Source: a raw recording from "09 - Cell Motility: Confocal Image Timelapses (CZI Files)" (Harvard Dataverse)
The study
Cells with a constitutive red reporter were imaged hourly in hydrogels in four sessions on 17-20 May 2023. The conditions are Control, Stiff and CondMed, inferred to mean untreated, stiffened gel and conditioned medium. Each has three gels, with three fields per gel. Cell type, species and gel composition are not stated; 3D culture is inferred.

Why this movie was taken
It is one field (Control, gel 2, field 1, first session) of a collection made for tracking cell motility, not chosen for what it shows. Left, grey: red reporter, maximum projection of 27 confocal planes (nominal step 5.67 µm). Right: the same signal in red over middle-plane brightfield, used by the authors to track gel drift. Each panel is 639 µm wide, 1.07 µm per pixel. There are 11 frames, 1 h apart, labelled hours 2-12; what hour 0 marks is unknown. Drift is uncorrected, so motion shared by the whole field is gel or stage drift. Projection hides depth, and cells can brighten or fade by entering or leaving the imaged depth. The brightest parts saturate. Brightfield also shows objects outside the imaged depth, so lack of red does not mean lack of reporter; any large round outlines are unidentified.

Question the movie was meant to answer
Do reporter-carrying cells in a control hydrogel change position or shape over these hours, apart from drift of the gel?

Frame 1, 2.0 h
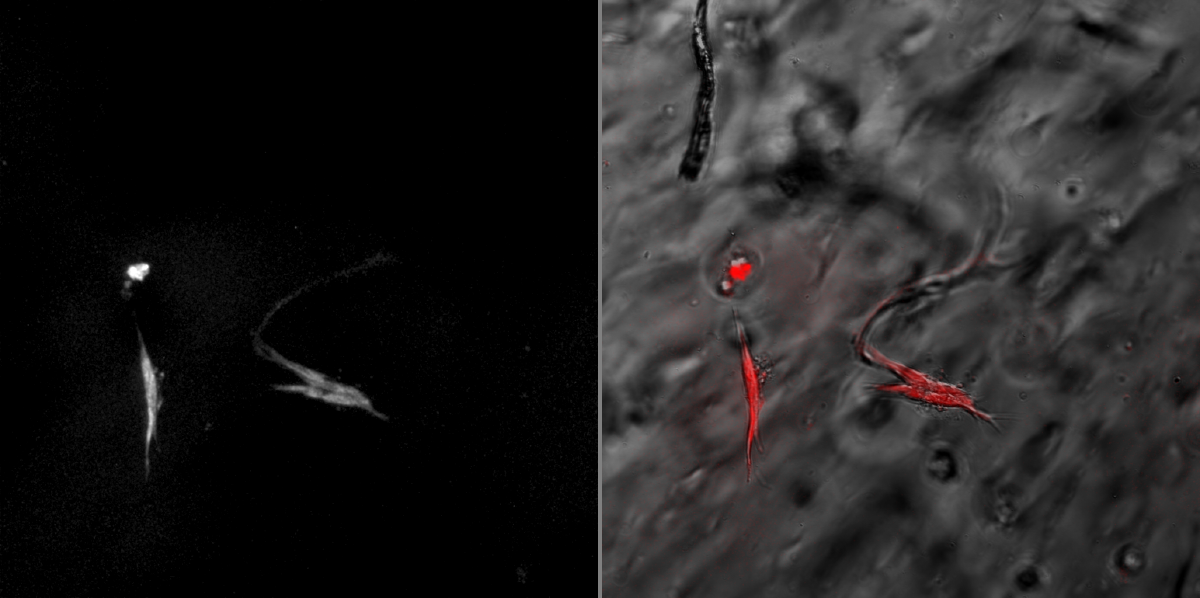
Reporter-carrying cells are embedded in an untreated hydrogel, probably in 3D, and the series asks whether they migrate or reshape over hours once shared gel drift is set aside. In other 3D matrices, elongated cells move by extending protrusions, gripping the matrix through adhesions and pulling the body forward by actomyosin contraction (PMC6980736). The surroundings must yield, be degraded or already offer a path.

Two cells are already well spread, so they have had time to polarise and find or make space. One is a slender spindle, roughly 180 µm long, with a single fine process at one end and a fork of one long and one short prong at the other. The other has a broader body with several pointed processes, and a faint reporter-positive strand runs from it around a sharp bend, following a curved structure in brightfield. The stretch joining strand and cell is broad, with two reporter-bearing edges around a darker gap. The strand could be a long cell process, a second thin cell or a fibre guiding the cell. Small granules or vesicles beside both bodies may be shed material or matrix debris.

The third reporter source is compact and saturated inside a round outline about 65 µm across. Its clumped, unspread form suggests a rounded or dying cell, but its identity is open. Elongation shows polarity, not movement; which ends lead cannot be told yet.

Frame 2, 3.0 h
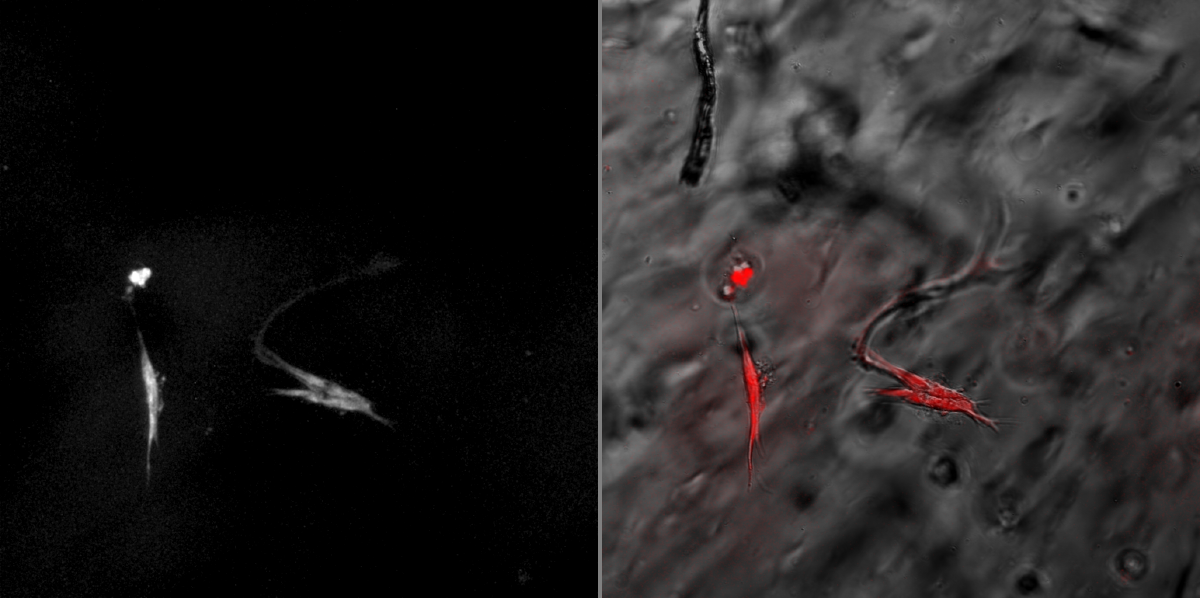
Once shared drift is removed, neither spread cell has migrated detectably this hour. The black fibre, the cell bodies and the compact saturated object all shift about 5 µm the same way, so the gel or stage moved and the cells stayed anchored in place.

The activity is at the spindle's thin end. Its fine process faces the round outline and now seems to reach that outline's edge, having gained perhaps 5-10 µm against the drift. That would fit a protrusion probing the matrix, probably driven by actin, with the body not yet following. A small depth change could also bring more of an existing process into view, so one interval cannot establish growth, contact or attraction.

The broader cell keeps its pointed processes, but the stretch joining it to the strand carries roughly a quarter less reporter relative to the cell bodies, with both its edges still visible. The connection may be starting to thin. The strand's far end looks slightly brighter and wider, yet both bodies also read 10-15% brighter this hour, so this says little about whether the strand is a cell process, a second thin cell or a fibre.

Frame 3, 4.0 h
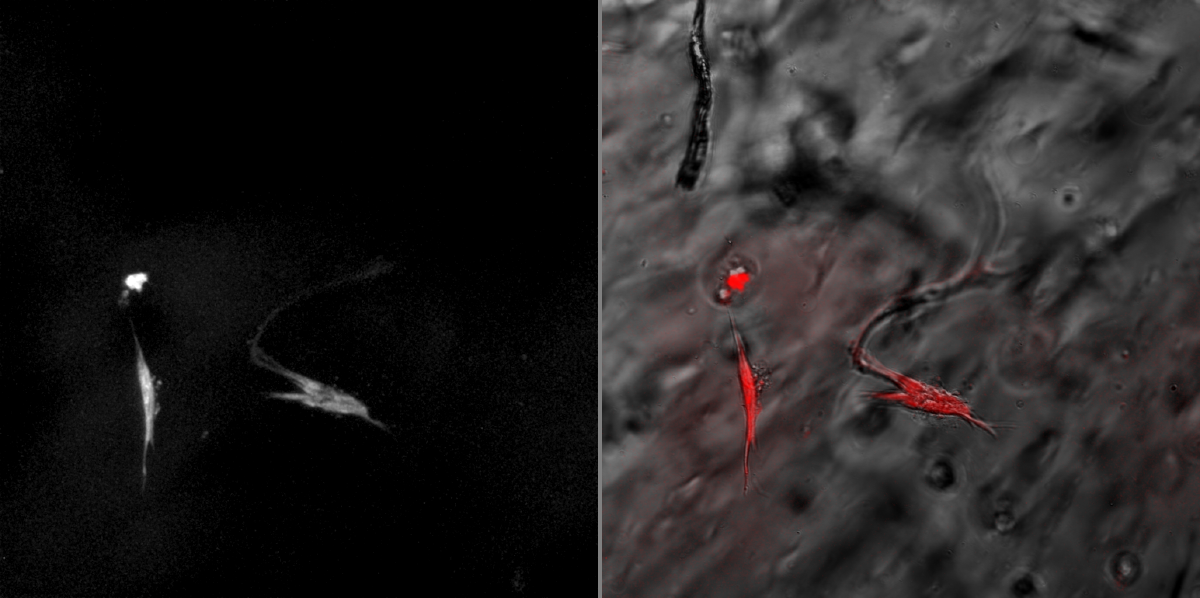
The cells are holding their positions: after subtracting a shared shift of about 5 µm, seen in the black fibre and the compact saturated object too, neither spread cell has moved detectably. Both stay elongated, so their polarity is stable without net translocation, probably because adhesions at opposite ends balance the pull of the contractile cell body.

The spindle's thin process has not advanced further. In brightfield it still ends at or within a few micrometres of the round outline's rim, but reporter has gone from its outermost stretch while the stretch behind it is fuller. The cytoplasm may be drawing back inside a process that still holds its tip. At the opposite end the shorter prong of the fork has shortened by roughly 10 µm, so the cell is trimming its protrusions while its body stays put.

The stretch joining the broader cell to the strand has lost about another fifth of its reporter, although its two edges are still apart. The strand's far end is not detectably different. The broader cell keeps its processes; its rougher surface could be small membrane activity, but focus could explain it equally well.

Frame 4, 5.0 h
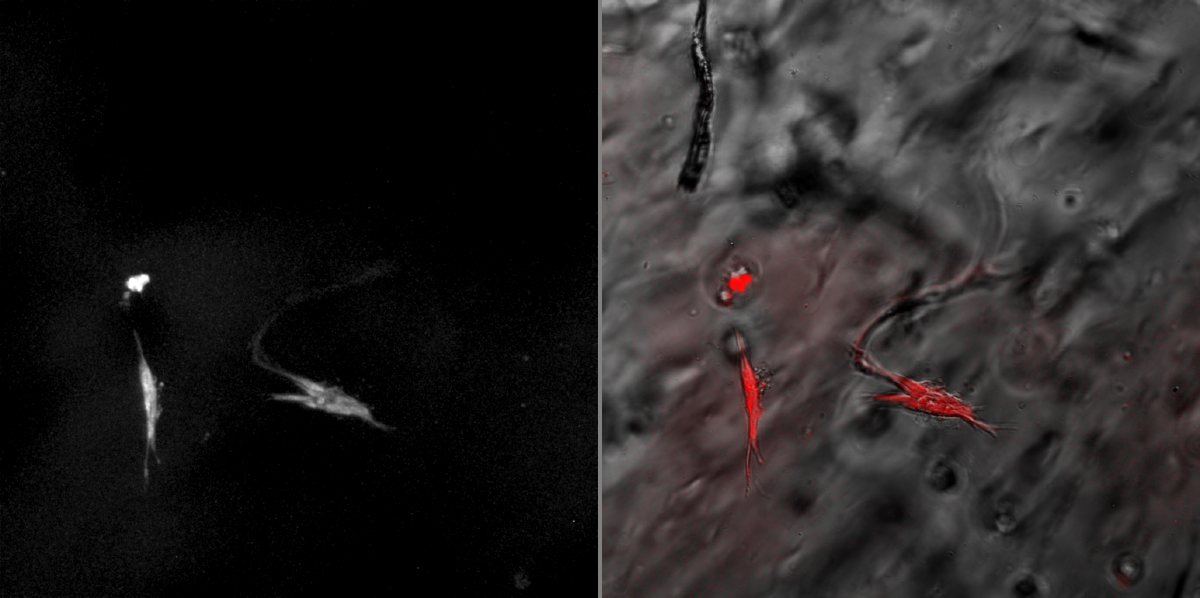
The spindle cell is remodelling its two ends in opposite ways while its body stays put. The fine process that faced the round outline has pulled back by roughly 15 µm. Its tip, seen near the rim an hour ago in brightfield, now ends well short in both brightfield and reporter, whereas shared drift is only about 2-3 µm. The loss of reporter from its outermost stretch at 4.0 h may therefore have been emptying before withdrawal. Probably the tip's adhesion to the matrix failed and actomyosin contraction drew the process in, although tilting out of the focal plane could hide part of it.

At the opposite end, the short prong of the fork has regained the roughly 10 µm it lost last hour and carries a bright spot of reporter at its tip, probably actin-driven re-extension along the same path. The thick cytoplasm at the base of the longer prong has meanwhile drawn back toward the body by about 5 µm. The body has not followed either end, so this is reshaping, not migration. The dark-rimmed disc around the shortened tip is unidentified; a blurred trace was already there.

The stretch joining the broader cell to the strand has narrowed as its two edges close together, and its reporter is about a quarter lower relative to the cells. The connection is thinning, through contraction or cytoplasm leaving it. The compact reporter source shows no clear change beyond drift.

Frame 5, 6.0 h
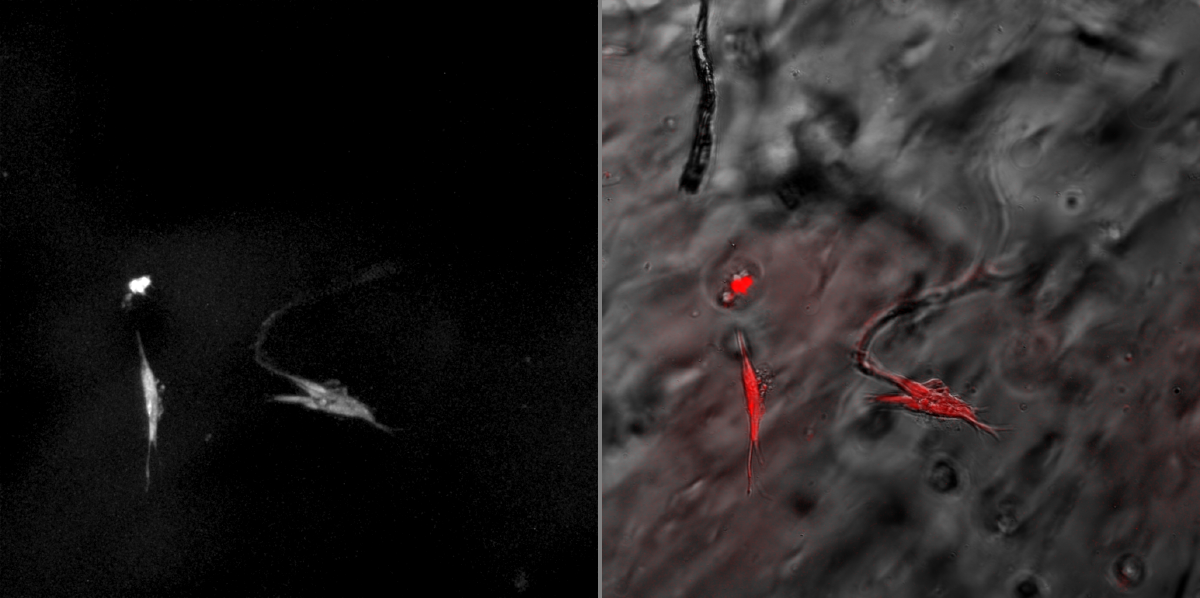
The spindle cell has paused rather than carried on retracting. Its shortened fine process moves only with the shared drift of about 2-3 µm. The process probably reached a tip adhesion that still holds, or contraction eased. Reporter is weaker in its last stretch while the outline persists in brightfield, which could mean thinning or a slight depth change. At the opposite end neither prong of the fork has clearly advanced, and the shorter one has lost most of the reporter spot at its tip while keeping its length in brightfield. The cell body has not followed, so the protrusions have not become migration.

The broader cell is the more active one: its upper margin now bulges outward by a few micrometres as looped membrane folds, in reporter as well as brightfield. This probably reflects local ruffling or a short new protrusion, although focus contributes to how sharp the folds look. Its pointed processes remain in place, which fits a cell reworking its surface while firmly anchored.

The strand is changing too. The limb just beyond its bend carries about 70% more reporter relative to the cells, while the stretch joining it to the broader cell has stopped fading. Cytoplasm may be moving along the strand away from the bend, which a bare fibre could not do. The compact reporter source shows no clear change.

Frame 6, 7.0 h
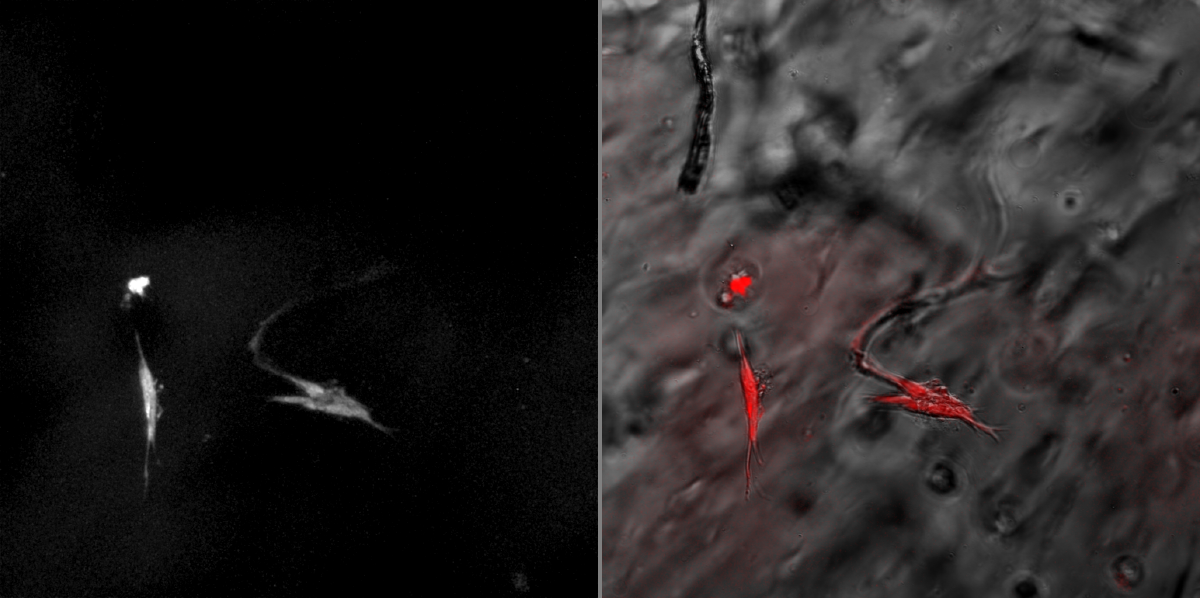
Both spread cells stay anchored while reshaping locally: their bodies move only with the 1-2 µm drift shared by the black fibre and the compact reporter source.

The clearest change is at the strand's bend. Reporter on the side away from the broader cell has more than doubled within the hour, while the stretch joining that cell stays about as thin and faint as before and the far end is no brighter. Cytoplasm has probably gathered at the bend, in a long process of the broader cell or a second thin cell lying against it. The steady joining stretch gives no sign that the material came through it this hour. A bare fibre now looks less likely, although a slight tilt in depth could still brighten one segment.

The broader cell's upper margin still bulges, but its smooth loops have become smaller, rougher folds. This fits membrane ruffles turning over without becoming a leading protrusion.

The spindle's shortened process holds its length, and reporter again reaches nearer its tip, so the dimming at 6.0 h was probably not progressive thinning. The fork persists; any gain by its longer prong is only a few micrometres, too small to call growth.

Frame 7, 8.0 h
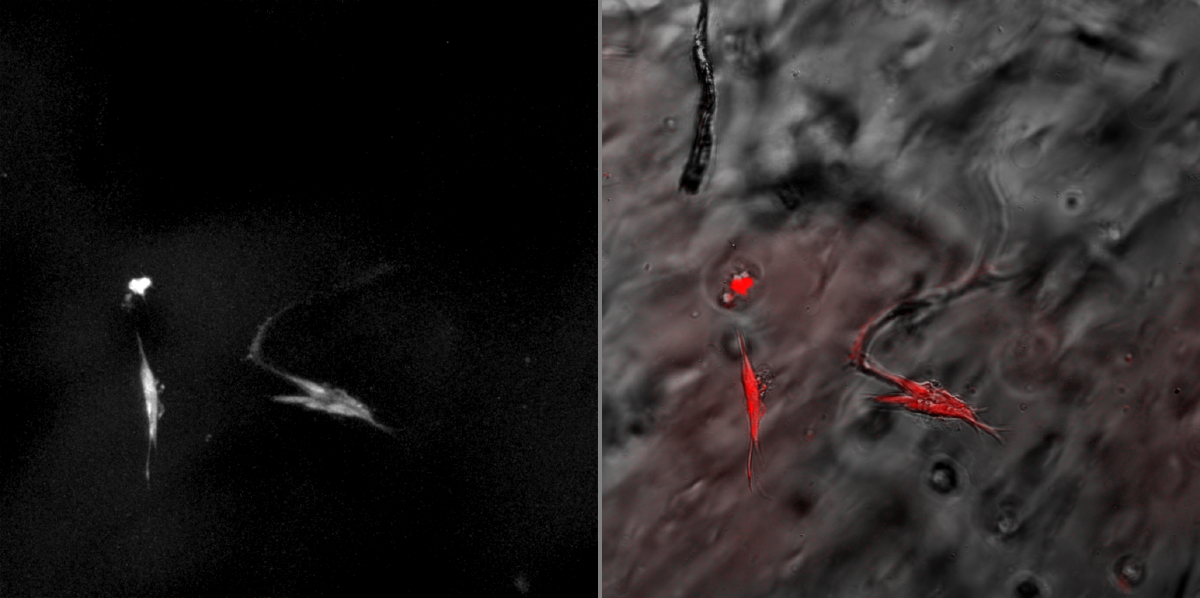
The spindle cell has drawn in part of its fork. The longer prong ends roughly 10 µm closer to the body in reporter and brightfield, against shared drift of only 1-2 µm, and the shorter prong is fainter and several micrometres shorter. Probably the branches' adhesions did not mature and contraction drew them in. A faint thread beyond the tip in brightfield could be a retraction fibre or a prong leaving the focal plane. The opposite process holds its length and the body stays put, so both ends have now been trimmed without migration.

The strand has begun to send out small side projections from the outside of its bend. Two short spurs, reaching roughly 10-15 µm, stand out in brightfield, and reporter enters at least one of them. The bend itself has kept the reporter it gained last hour and looks rougher and more granular, while the far end is slightly dimmer. Retained cytoplasm with new spurs fits a living process extending filopodia-like protrusions better than a passive fibre.

The broader cell stays anchored, its margin still folded; the compact source is unchanged.

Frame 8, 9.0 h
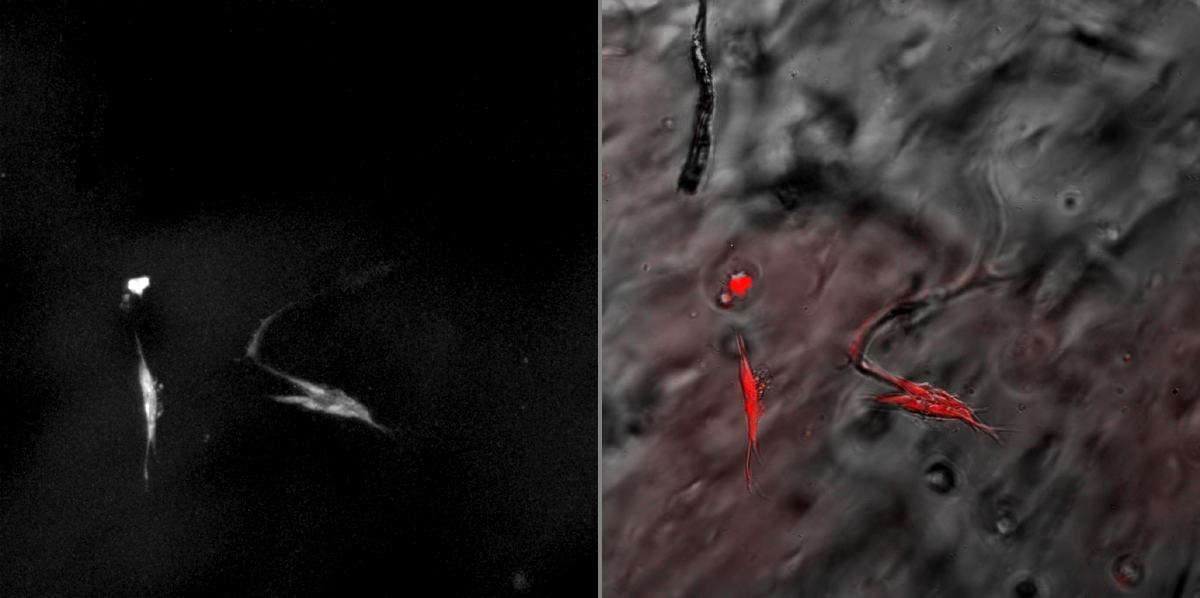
The spindle cell is re-extending its fork, so its protrusion is fluctuating rather than steadily withdrawing. The shorter prong has regained roughly 6 µm and the longer one a few micrometres at most, with both distinct again in brightfield, against a shared drift of only 1-2 µm. The branches probably regrew by actin assembly along the same path, or they never fully withdrew and tilted out of focus. The opposite process holds its length and the body has not advanced.

The strand's bend goes on filling. Its reporter is about a fifth stronger relative to the cells, now as a smooth, swollen segment, and the spur on its outer side carries a separate reporter spot some 15 µm out. Just on the broader cell's side of the bend, reporter has fallen by about a third. Cytoplasm may therefore be concentrating in the bend at the expense of its connection to the broader cell, as in a process pulling its contents forward.

The broader cell's upper margin has flattened, with lower, less looped folds. This fits ruffles subsiding without building a leading protrusion, although focus may contribute. Both spread cells remain anchored, and the compact source shows no clear change.

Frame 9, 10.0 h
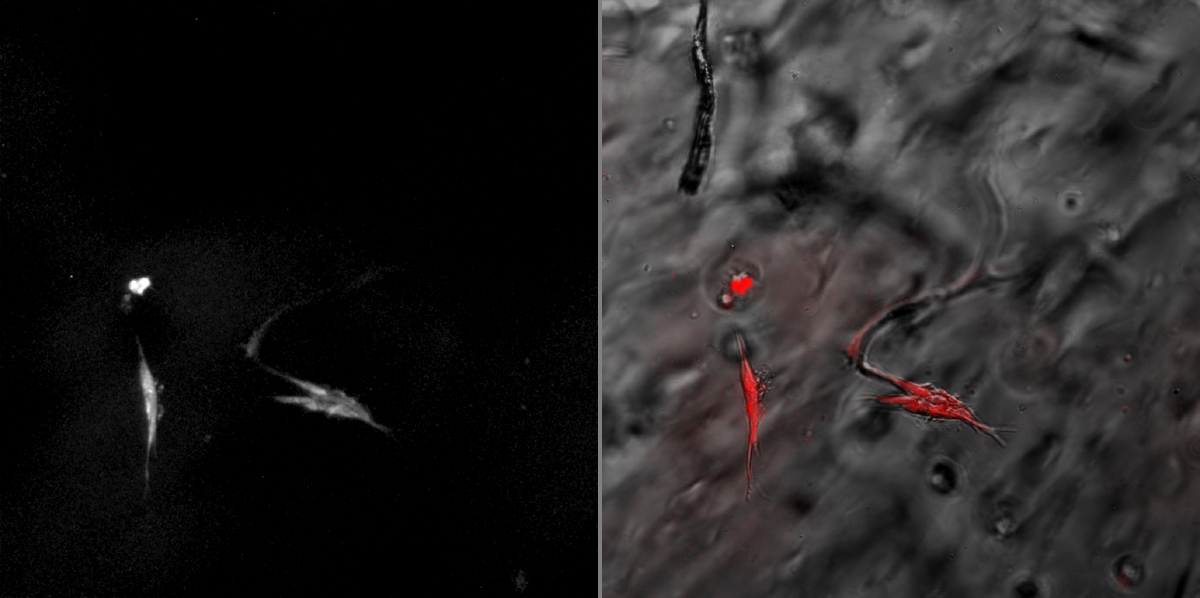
The connection between the broader cell and the strand is fading. Reporter in the joining stretch has dropped by about 40% in this hour, and by more just before the bend, whereas the cell bodies read only 15-20% dimmer. The bend keeps its share and stays swollen, and the spur seen earlier has been replaced by short stubs of roughly 10-15 µm, one pointing in a new direction. Either a process of the broader cell is being drawn out to a thread, or a second cell is letting go of its neighbour. The dark line in brightfield still bridges the gap, so something other than bulk cytoplasm may span it.

The spindle cell is still pushing out its forked end without moving its body. The longer prong is faint but reaches perhaps 5-10 µm farther in reporter and brightfield, while the compact source and the granules beside the cell shift only about 1 µm. This is probably actin assembly, though a slight tilt could add to it. The shorter prong has lost roughly 7 µm, so the two prongs are changing in opposite directions. The opposite tip is at most a few micrometres shorter, too little to call retraction.

The broader cell's upper margin is rough again, which fits continued ruffling. Both cells remain anchored.

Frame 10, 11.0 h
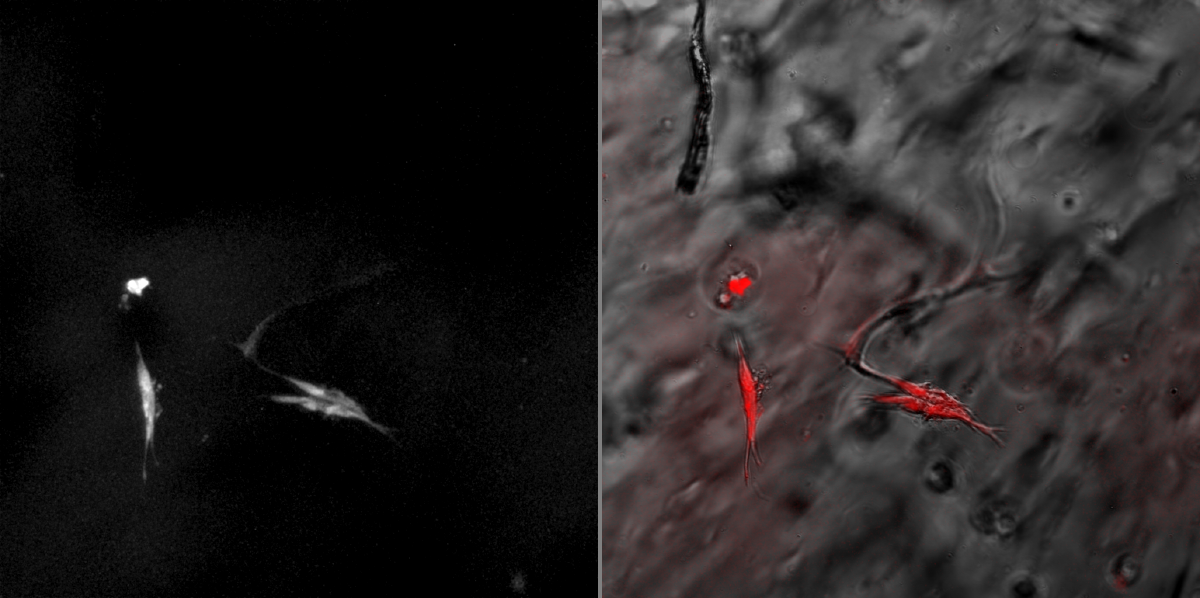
The strand throws out a long, pointed spike from the outside of its bend. In brightfield the spike now reaches about 40 µm from the bend, at least 25 µm beyond the earlier stubs. Reporter fills only its inner half, about 10 µm farther than before, with a faint spot near the tip. The bend itself has broadened into a triangle at the spike's base. Probably actin pushed out a thin protrusion and cytoplasm is following it. This is the best evidence yet for a living strand rather than a bare fibre, either a process of the broader cell or a second cell. The stretch joining it to the broader cell has thinned to a thread, with another 40% or so of its reporter lost.

The spindle cell is trading one branch for another at its forked end. Its longer prong, still pushing out an hour ago, is roughly 15 µm shorter, with reporter collected in a slight swelling at its tip. The shorter prong has splayed outward and gained perhaps 6-8 µm. Probably one branch lost its grip and was drawn in by contraction while actin extended the other. The opposite tip has also drawn back by about 5 µm, yet the body has not moved beyond the shared drift of 2-3 µm. The broader cell's body stays anchored.

